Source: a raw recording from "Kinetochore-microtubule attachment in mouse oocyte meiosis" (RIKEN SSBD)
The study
The authors ask how attachments between kinetochores and spindle microtubules are regulated over time and space in oocyte meiosis, and whether this depends on the stretching of chromosomes.

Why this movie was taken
It is one of several oocytes filmed with the same two kinetochore markers at different stages: the first hours of meiosis I, about 5-6 h into it, and meiosis II. Such recordings allow kinetochore positions to be compared between stages. The file and folder names say meiosis II, although the archive's title says meiosis I; the exact stage at the first frame is not recorded. 'Nuf' in the file name is not explained. The oocyte expresses Hec1-mEGFP (green, outer kinetochore) and tdTomato-CENP-C (magenta, inner kinetochore). Left: confocal maximum projection of 30 planes 0.5 µm apart, so depth is lost. Right: transmitted light, middle plane only. Each panel is 27 µm wide. 31 frames, about 1 min apart, 0 to 29.9 min; 11 are missing and black. Contrast is fixed per channel, so a weak channel can show mostly background; bleaching is uncorrected. Whole-field jumps are probably re-centring. No treatment is stated. The record does not identify the elongated green objects.

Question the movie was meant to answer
How are the kinetochores arranged at this stage, and do their positions and spacing change over half an hour?

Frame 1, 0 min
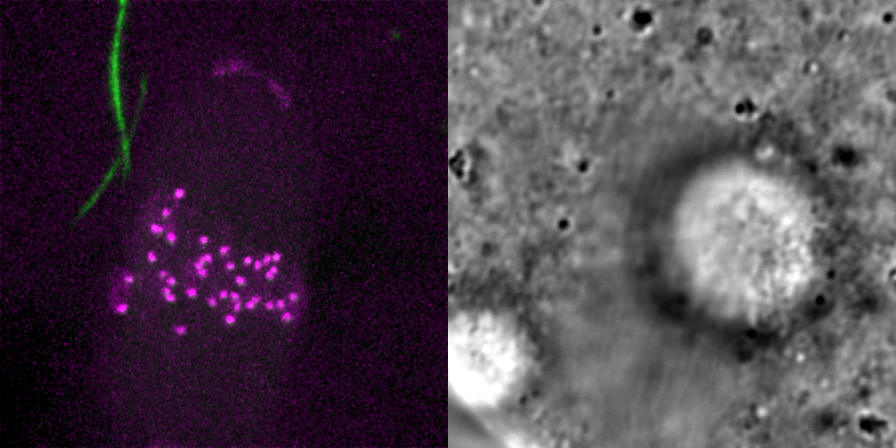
This is part of a mouse oocyte, where kinetochores couple chromosomes to spindle microtubules. CENP-C marks the inner kinetochore beside centromeric chromatin, and Hec1 belongs to the outer Ndc80 complex that binds microtubules. In normal meiosis II, each of the 20 chromosomes keeps two sister kinetochores joined by centromeric cohesion. Microtubules from opposite poles pull the sisters apart, so alignment and spacing reflect attachment and tension. The recording tests whether that arrangement holds over half an hour.

The kinetochores are gathered but incompletely aligned. Several dozen CENP-C foci form a loose band about 11 µm long, probably the metaphase plate seen roughly edge-on. A small group lies off one end and a few foci sit outside the band, although projection could exaggerate or hide such scatter. The count cannot settle the stage: 40 single sister kinetochores in meiosis II and 40 fused sister pairs in meiosis I would look alike in number. Faint CENP-C haze extends either side of the band and ends in an arc on one side, possibly outlining the spindle and a pole.

Hec1 is faint but present at nearly every CENP-C focus, so these kinetochores have assembled their outer, microtubule-binding layer; whether each is attached cannot be read from that. The far brighter Hec1-channel filaments lie away from most kinetochores. Similar filaments occur in other oocytes expressing this construct, even before the nuclear envelope breaks down, so they are probably cytoplasmic Hec1-mEGFP assemblies. The round body in transmitted light remains unidentified.

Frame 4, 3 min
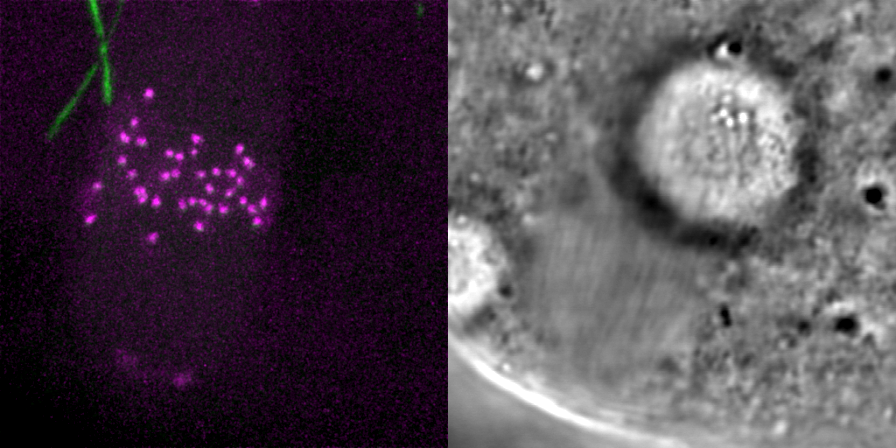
The spindle is holding its kinetochores in place. The outlying group, the scattered foci and both ends of the band keep their relative positions and spacing; all moved about 6 µm together with the round body, which indicates re-centring. Inside the band a few foci have apparently shifted by up to about 1 µm, probably small chromosome oscillations on dynamic microtubules, although identities are uncertain across this gap.

The new view reveals a second weak CENP-C arc about 11 µm from the band, opposite the first. This strengthens the reading of two spindle poles, roughly 23 µm apart, with the kinetochores near the equator. Fine striations in the organelle-poor cytoplasm between band and pole run along this axis, consistent with bundled microtubules.

That pole lies only a few micrometres from what looks like the oocyte surface, with the spindle nearly perpendicular to it. Meiosis II spindles in mouse usually lie parallel to the cortex [PMC8448345], but another oocyte of this series labelled meiosis II also points a pole at the surface, so orientation does not tell the stage.

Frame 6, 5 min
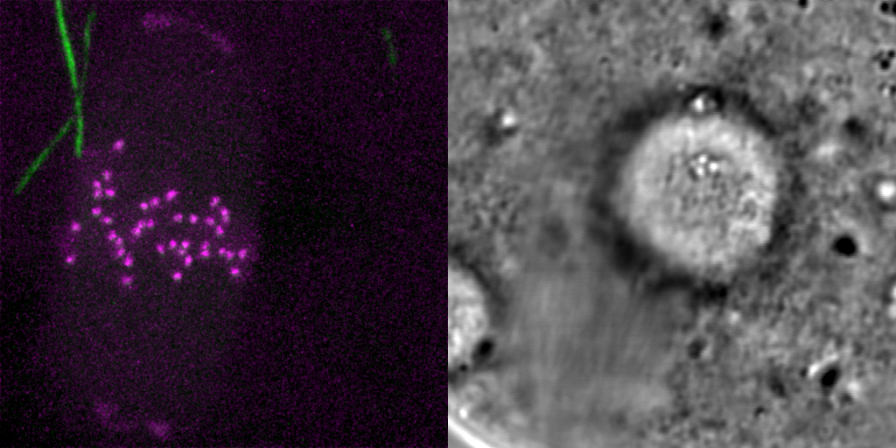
The spindle remains in a metaphase-like steady state. Both weak CENP-C arcs are now visible together, about 24 µm apart, with the kinetochore band roughly midway between them. This measures directly the pole separation previously pieced together from different views, with no clear lengthening. Each arc is about 4-5 µm wide, which would suit the broad poles of a mouse oocyte spindle, built without centrioles, though why CENP-C would collect there is unclear.

After allowing for whole-field movement, most kinetochores shift by less than 0.5 µm. The lateral pair moves about 0.5 µm toward the pole farther from the cortex without joining the band, as expected for small oscillations or slight tilting of the spindle. No group separates toward the poles, so anaphase has not begun.

On one half of the band, foci form two loose tiers about 2 µm apart along the spindle axis. These could be bi-oriented partners, but projection prevents reliable pairing.

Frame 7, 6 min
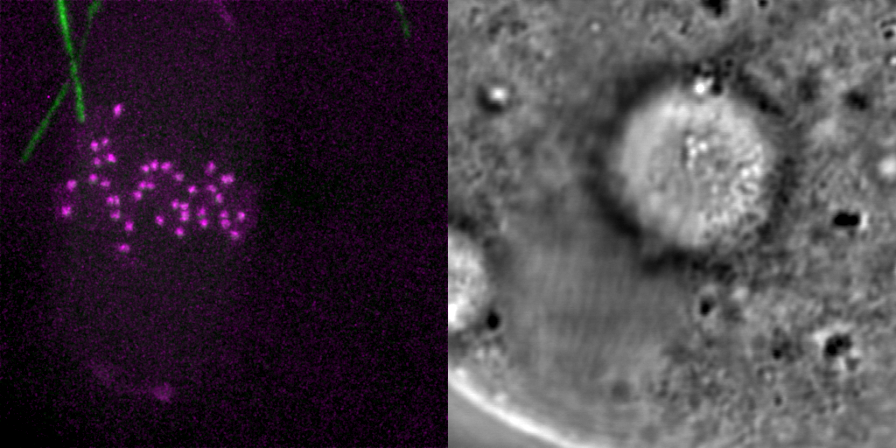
The spindle keeps its kinetochores in metaphase while individual chromosomes jiggle about the equator. Nearly everything moved about 2 µm together, so this is mostly a field shift. With it subtracted, most CENP-C foci stay within roughly 0.5 µm of their earlier places, and the visible parts of the two arcs stay about the same distance apart, so the spindle is not elongating.

The lateral pair shows the clearest independent movement. It goes a further 0.4-0.8 µm toward the pole farther from the cortex, the same direction as before. Its trailing focus moves more, so their projected spacing falls from about 2.0 to 1.7 µm. If these are partners on one chromosome, tension across it may have eased; tilting in depth would look similar.

Near mid-band, a few foci move inward from both sides by about 0.5 µm, blurring the two loose tiers. Those tiers are therefore weak evidence for fixed partners. Poleward separation has not started.

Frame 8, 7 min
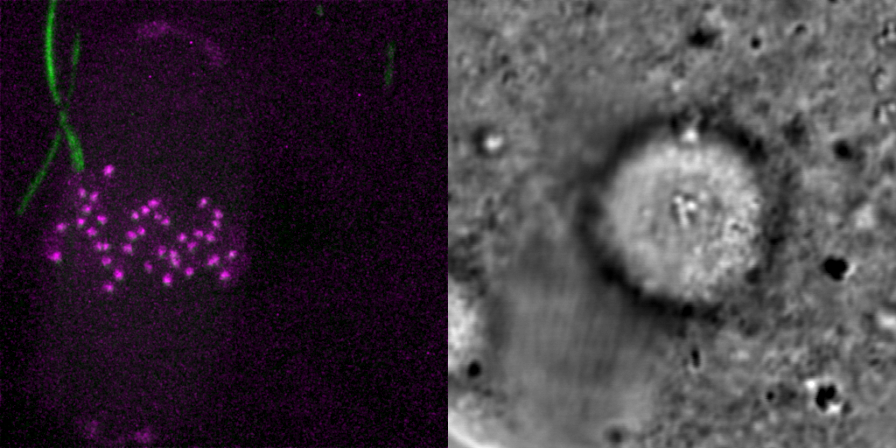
The spindle is drawing its most scattered kinetochores back toward the equator, consistent with late congression or oscillation. At the end of the band with the outlying group, the axial spread of CENP-C foci falls from about 8.3 to 7.1 µm, a difference that whole-field movement cannot explain. The outermost focus and a couple of neighbours shift roughly 0.5-0.9 µm equatorward, while the farthest focus on the cortical side comes in by about 0.4 µm. Growth and shortening of kinetochore microtubules, with motors pushing on chromosome arms, could drive this.

At the opposite end the foci do not move as one: several shift 0.4-0.7 µm away from the cortex while others stay or move slightly the other way. The lateral pair nearly stops, and its spacing recovers to about 1.8 µm, so its earlier drift and narrowing look like fluctuation rather than lasting loss of tension.

The poles remain about 24 µm apart, with no anaphase separation. The Hec1-channel filaments move somewhat differently from nearby kinetochores, suggesting they are not firmly tied to them.

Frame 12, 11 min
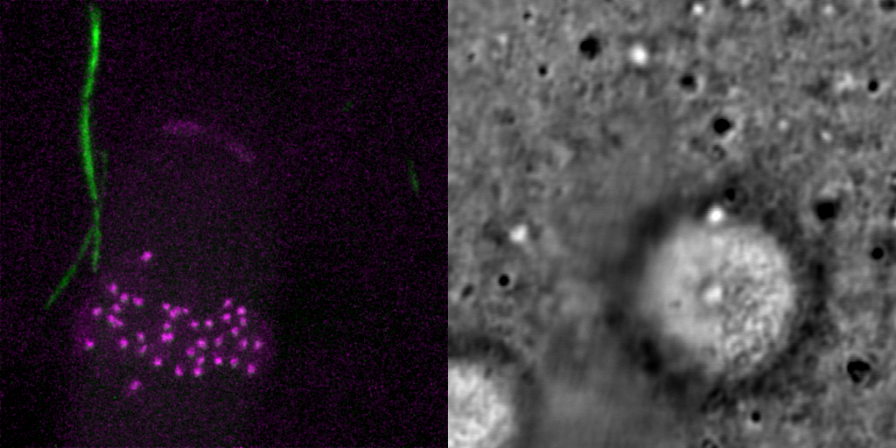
The spindle remains in metaphase, but its outermost kinetochores have spread apart again. The axial range at the scattered end returns to about 7.8 µm, most of this by 8 min, so the earlier narrowing of its extremes was at least partly reversible. The band as a whole has not fully re-widened: the CENP-C foci scatter about its midline by roughly 1.6 µm (standard deviation), against 1.7-1.8 µm during the first 5 min. Oscillation and slow congression may both be at work.

After allowing for a shared field shift of about 6 µm, the outermost kinetochore moves roughly 0.6 µm toward the pole farther from the cortex and as far sideways, while its probable companion settles toward the band. Their gap grows from about 1.8 to 2.8 µm, so what began as an outlying group is becoming one isolated kinetochore. On the cortical side, the farthest CENP-C focus now stands about 2 µm from its likely neighbour, up from 1 µm. Changing kinetochore-microtubule lengths could produce these excursions, as could turning of a chromosome in depth. The lateral pair is back at about 2.0 µm, its spacing near the start, suggesting fluctuating stretch or tilt rather than progressive loss of tension.

The opposite end stays compact, and the visible polar arc remains about 12 µm from the band. The other pole is out of view, so spindle length cannot be checked. No coordinated separation indicates anaphase.

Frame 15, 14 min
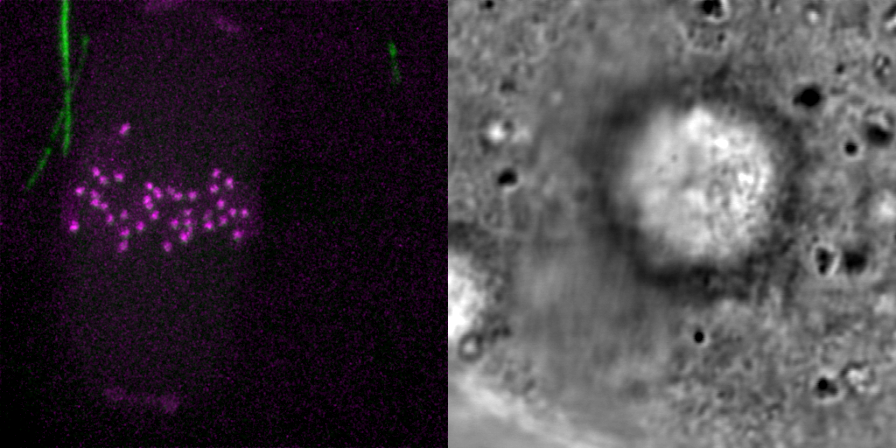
The spindle stays in metaphase while one kinetochore swings back toward the equator. The farthest cortical-side CENP-C focus moves about 1 µm inward relative to nearby foci, cutting the axial range at the scattered end from 7.8 to about 7.0 µm, mostly by 12 min. It also lies closer to its likely neighbour, 1.6 rather than 2.0 µm away. This supports reversible oscillation, probably through growth and shortening of kinetochore microtubules. The outermost focus on the other side has not congressed, and still stands about 3 µm beyond the nearest band foci.

The lateral pair widens slightly to about 2.2 µm, giving no sign of lasting tension loss.

Beyond the shared field shift, the scattered end moves cortexward relative to the opposite end, and the far polar arc appears to turn similarly, so the whole spindle probably tilts by a few degrees. Some opposing movements at the band's ends at 7 min may have been tilt too. With both arcs partly visible again, the poles remain roughly 24 µm apart: no elongation or anaphase.

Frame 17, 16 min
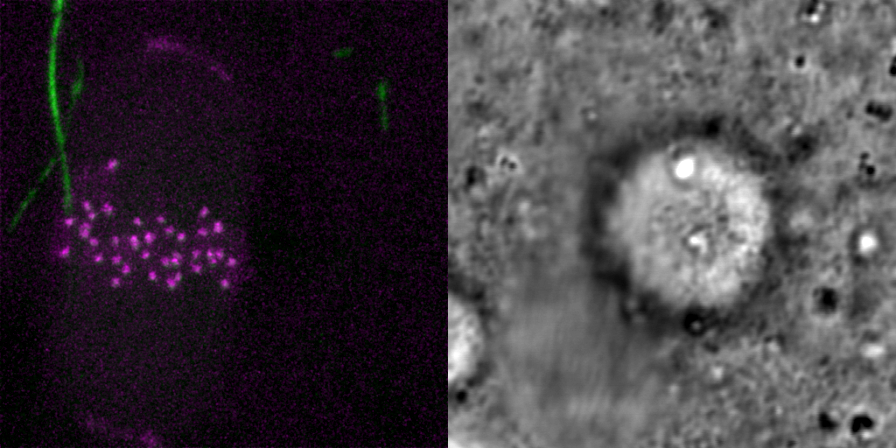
The spindle remains in metaphase and probably rocks back: the band end opposite the outlying group moves about 0.5-0.8 µm cortexward relative to the scattered end, reversing the earlier tilt. The line joining the polar arcs turns the same way by a few degrees. Pulling or pushing on the spindle by cytoplasmic actin or microtubules could cause this, although rotation of the whole oocyte is not excluded.

With that turn and the shared field shift of about 2 µm allowed for, most CENP-C foci hold their arrangement. The outermost kinetochore still stands nearly 3 µm beyond the band, so it has not congressed. The lateral pair narrows from about 2.2 to 1.9 µm, within its earlier fluctuations.

Both arcs are now well seen, 23-24 µm apart and about equally far from the band, so there is no elongation or anaphase. A Hec1-channel filament now ends beside a lateral focus, but its different motion and the projection argue against calling this an attachment.

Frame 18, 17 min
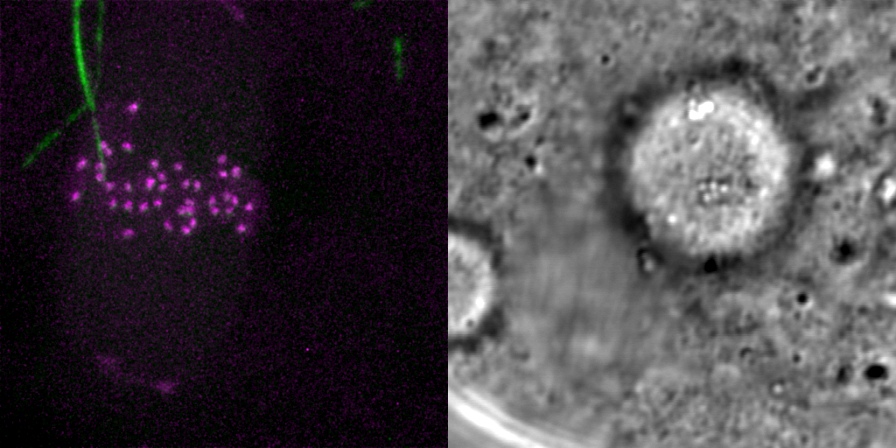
The spindle remains in metaphase, with its kinetochores making only small, uncoordinated adjustments. After a shared field shift of about 3.4 µm, most CENP-C foci stay within 0.4 µm of their earlier places. At the scattered end, two foci near the outermost kinetochore move slightly away from the cortex while the farthest cortical-side focus moves 0.3-0.4 µm toward it, widening the axial range from about 7.1 to 7.6 µm. This suits oscillation on dynamic microtubules, but small depth changes could contribute. The outlier still sits about 2.5 µm beyond its nearest neighbours, and the lateral pair measures about 2.0 µm, without lasting tension loss.

The cortical-side polar arc keeps roughly its distance from the band and remains near the oocyte surface; the opposite arc is mostly out of view, so spindle length cannot be checked. No anaphase separation appears.

The long Hec1-channel filament slides 1.5-2 µm relative to the lateral pair and now overlaps other band foci, further evidence against stable attachment.

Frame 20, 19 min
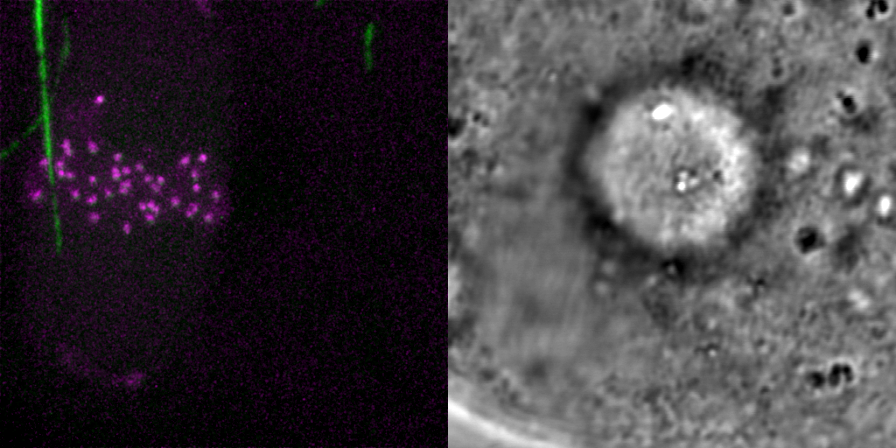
The spindle stays in metaphase, with individual kinetochores moving while the band as a whole holds its orientation. Beyond a shared field shift of just over 2 µm, the two ends differ by only about 0.2 µm along the spindle axis, within the scatter of single foci, and the cortical-side polar arc follows the band. The tilting seen at 14 and 16 min has therefore not clearly recurred.

The farthest cortical-side CENP-C focus at the scattered end moves about 0.6-0.7 µm toward the equator, reversing its last excursion and cutting the axial range from 7.6 to about 7.0 µm. Oscillation on kinetochore microtubules remains the likely cause. The outermost kinetochore does not follow: it stands 2.8 µm beyond its nearest neighbour, up from about 2.4 µm. The lateral pair holds at 2.0 µm, and no anaphase separation appears.

The Hec1-channel filament now crosses the band into the cortical half-spindle without visibly dragging kinetochores along.

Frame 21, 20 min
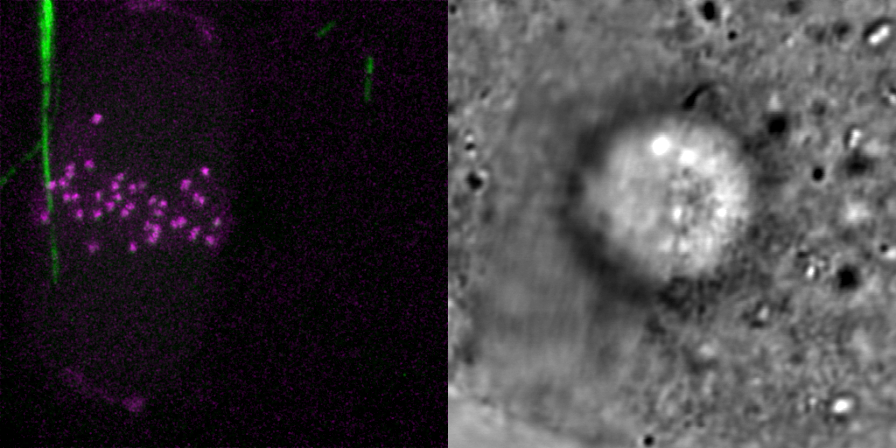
The spindle stays in metaphase, and a kinetochore at its scattered end swings outward again. Beyond a shared field shift of about 1.3 µm, the farthest cortical-side CENP-C focus moves about 0.5 µm toward the cortex, reversing the last interval's inward move. Its likely neighbour shifts the other way, so their gap grows from about 0.9 to 2.1 µm and the axial range from 7.0 to 7.7 µm. The 11 min frame showed a similar gap, which favours reversible oscillation or stretch over progressive separation. A depth change could contribute, as the transmitted-light plane seems to have shifted within the oocyte.

The opposite end also loosens slightly, from about 3.6 to 4.2 µm, but mid-band foci do not separate poleward. The outermost kinetochore remains 2.8 µm beyond its neighbour, and the lateral pair holds near 1.9 µm. Both polar arcs are visible again, still about 24 µm apart, so the spindle is not elongating. The two ends of the band shift about equally, so its orientation is again unchanged.

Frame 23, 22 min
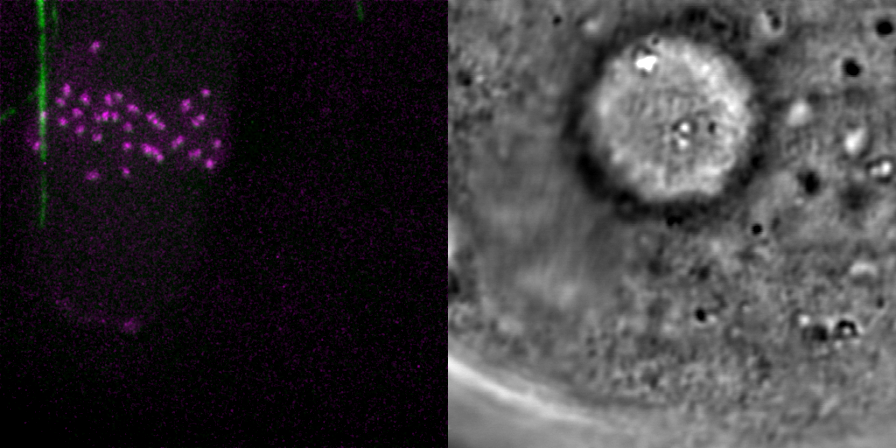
The spindle stays in metaphase, with kinetochores at its scattered end still moving individually. Beyond a shared field shift of about 4.7 µm, which the visible polar arc and the opposite band end both follow, the farthest cortical-side CENP-C focus and the outermost focus each move about 0.4 µm toward the cortex. The axial range therefore stays near 7.8 µm. Some foci between them do not follow, so this looks more like uneven chromosome oscillation or depth change than rigid tilt. The outermost kinetochore remains about 3 µm from its neighbours. One lateral focus is probably hidden by a Hec1-channel filament, making the pair's spacing unreliable.

The cortical-side arc holds its distance from the band, so no poleward separation appears; the other pole is out of view. The gap between this arc and the oocyte surface seems to widen from about 3 to 5 µm, but the transmitted-light plane has changed depth, so the true distance of the pole from the cortex remains uncertain.

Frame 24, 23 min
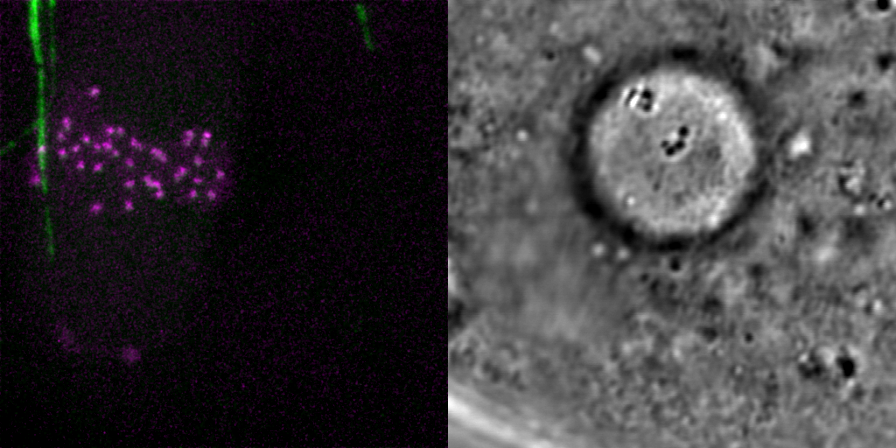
The spindle stays in metaphase, but the most outlying kinetochore has begun to swing back toward the equator. Beyond a shared field shift of about 2 µm, the outermost CENP-C focus moves roughly 0.8 µm inward, so its gap to the nearest band focus falls from about 3.1 to 2.5 µm. The farthest cortical-side focus stays with the field, so the axial range there falls from 7.8 to about 7.0 µm.

At the opposite end, the outermost focus on the same side also comes in by about 0.6 µm, narrowing that end from about 4.3 to 3.6 µm. Intervening foci do not all follow, so individual oscillation, perhaps as microtubules shorten toward the cortical pole, fits better than tilt. The transmitted-light plane has again changed depth, so reorientation in depth could contribute. Similar narrowings have reversed, so congression is not established.

The cortical-side arc remains roughly 10-11 µm from mid-band, and no poleward separation appears.

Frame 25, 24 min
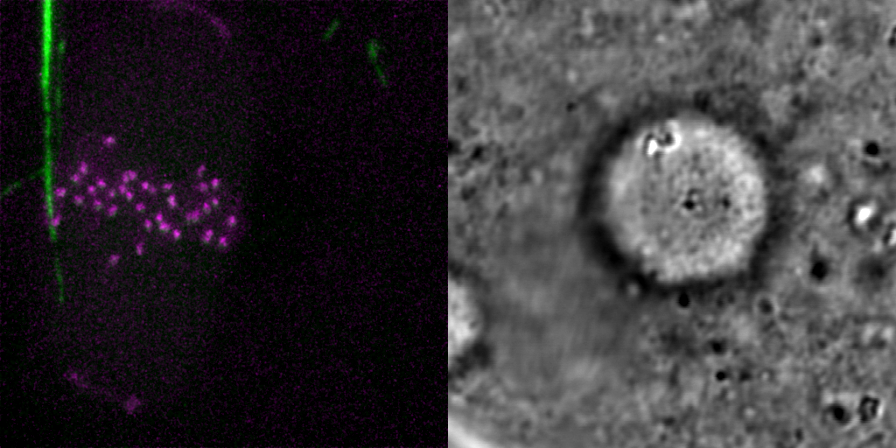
The spindle stays in metaphase, with its pole spacing unchanged while kinetochores at both ends of the band move outward. Both polar CENP-C arcs are visible again, roughly 24 µm apart, so neither elongation nor anaphase is evident after about 24 minutes.

Beyond a shared field shift of about 3 µm, the farthest cortical-side focus at the scattered end moves about 0.5 µm toward the cortex, partly restoring its axial range from 7.0 to 7.3 µm. At the opposite end, one focus now stands nearly 1 µm beyond its neighbours, away from the cortex, so the spread there returns to about 4.3 µm. The 23 min narrowing was therefore largely reversible, probably microtubule-driven oscillation, though depth change could contribute.

The outermost kinetochore alone keeps its inward gain, 2.2-2.5 µm from its neighbours, without joining the band. The lateral pair measures about 1.8 µm, within its usual range. The spindle probably also tilts again by a few degrees, as the cortical-side arc lags sideways behind the band.

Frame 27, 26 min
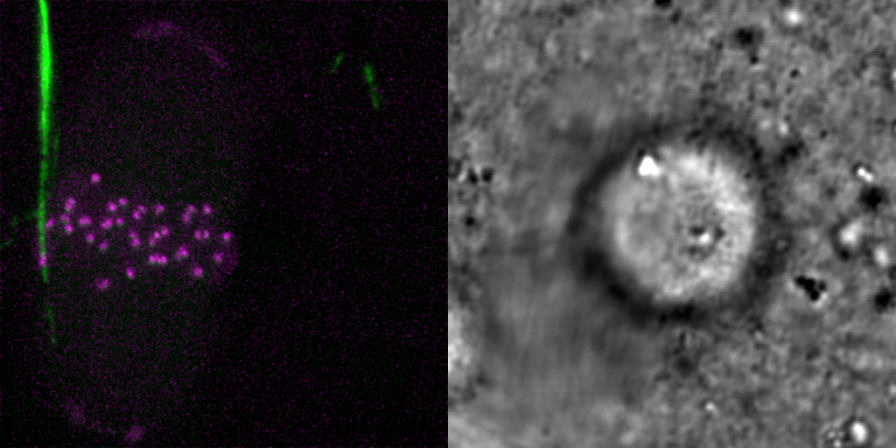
The spindle stays in metaphase while its kinetochores gather more tightly about the equator. Beyond a shared field shift of just under 2 µm, the outermost and farthest cortical-side CENP-C foci approach each other, cutting the scattered end's axial range from about 7.2 to 6.4 µm, the narrowest so far. The opposite end narrows from about 4.3 to 3.7 µm, so its 24 min excursion was again reversible.

The outermost kinetochore now stands about 2.0-2.1 µm from its neighbours, down from roughly 3.1 µm at 22 min. Its sustained inward movement makes slow congression more plausible, probably through changing microtubule lengths and pushing on chromosome arms. It has not joined the band, however, and depth changes could contribute.

The lateral pair seems to widen to about 2.2 µm, though a Hec1-channel filament overlaps one focus. Both polar arcs are visible, still about 24 µm apart with the band midway: there is no elongation or anaphase.

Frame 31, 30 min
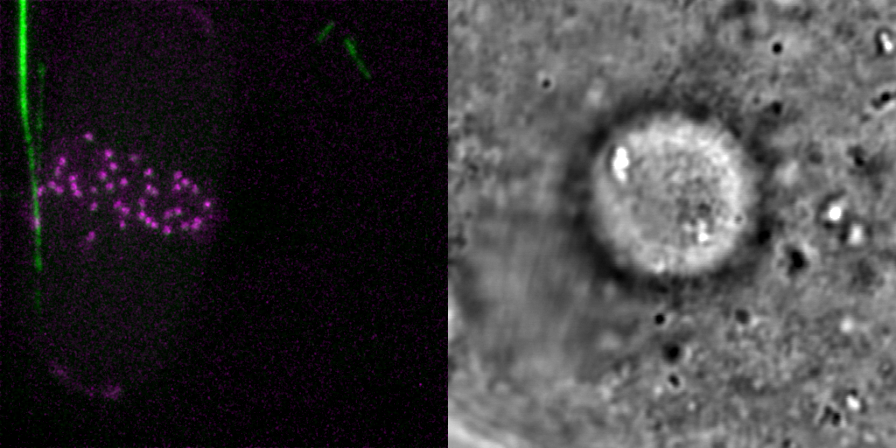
The spindle ends the half hour still in metaphase, with its scattered kinetochores gathered more tightly. Both polar CENP-C arcs were about 24 µm apart at 29 min. One is now partly out of view, but no group has moved poleward.

Beyond a shared field shift of about 2.5 µm, the farthest cortical-side focus moves roughly 0.4-0.5 µm toward the equator by 29 min and stops. The scattered end's axial range falls from 6.4 to 5.8 µm, then relaxes to about 6.1. The outermost kinetochore's smallest gap shrinks to about 1.6 µm, but mainly because a probable neighbour moves outward, so this interval does not itself show it congressing. Uneven oscillation on dynamic microtubules, or turning in depth, fits better. The lateral pair stays near 2.0 µm.

The band thus keeps its place midway between the poles while individual kinetochores fluctuate by up to about 1 µm, but it is now narrower: CENP-C foci scatter about its midline by roughly 1.3 µm, against 1.7-1.8 µm in the first 5 min. Hec1 is still present at the foci, so the outer kinetochores persist, although its presence alone does not prove attachment.

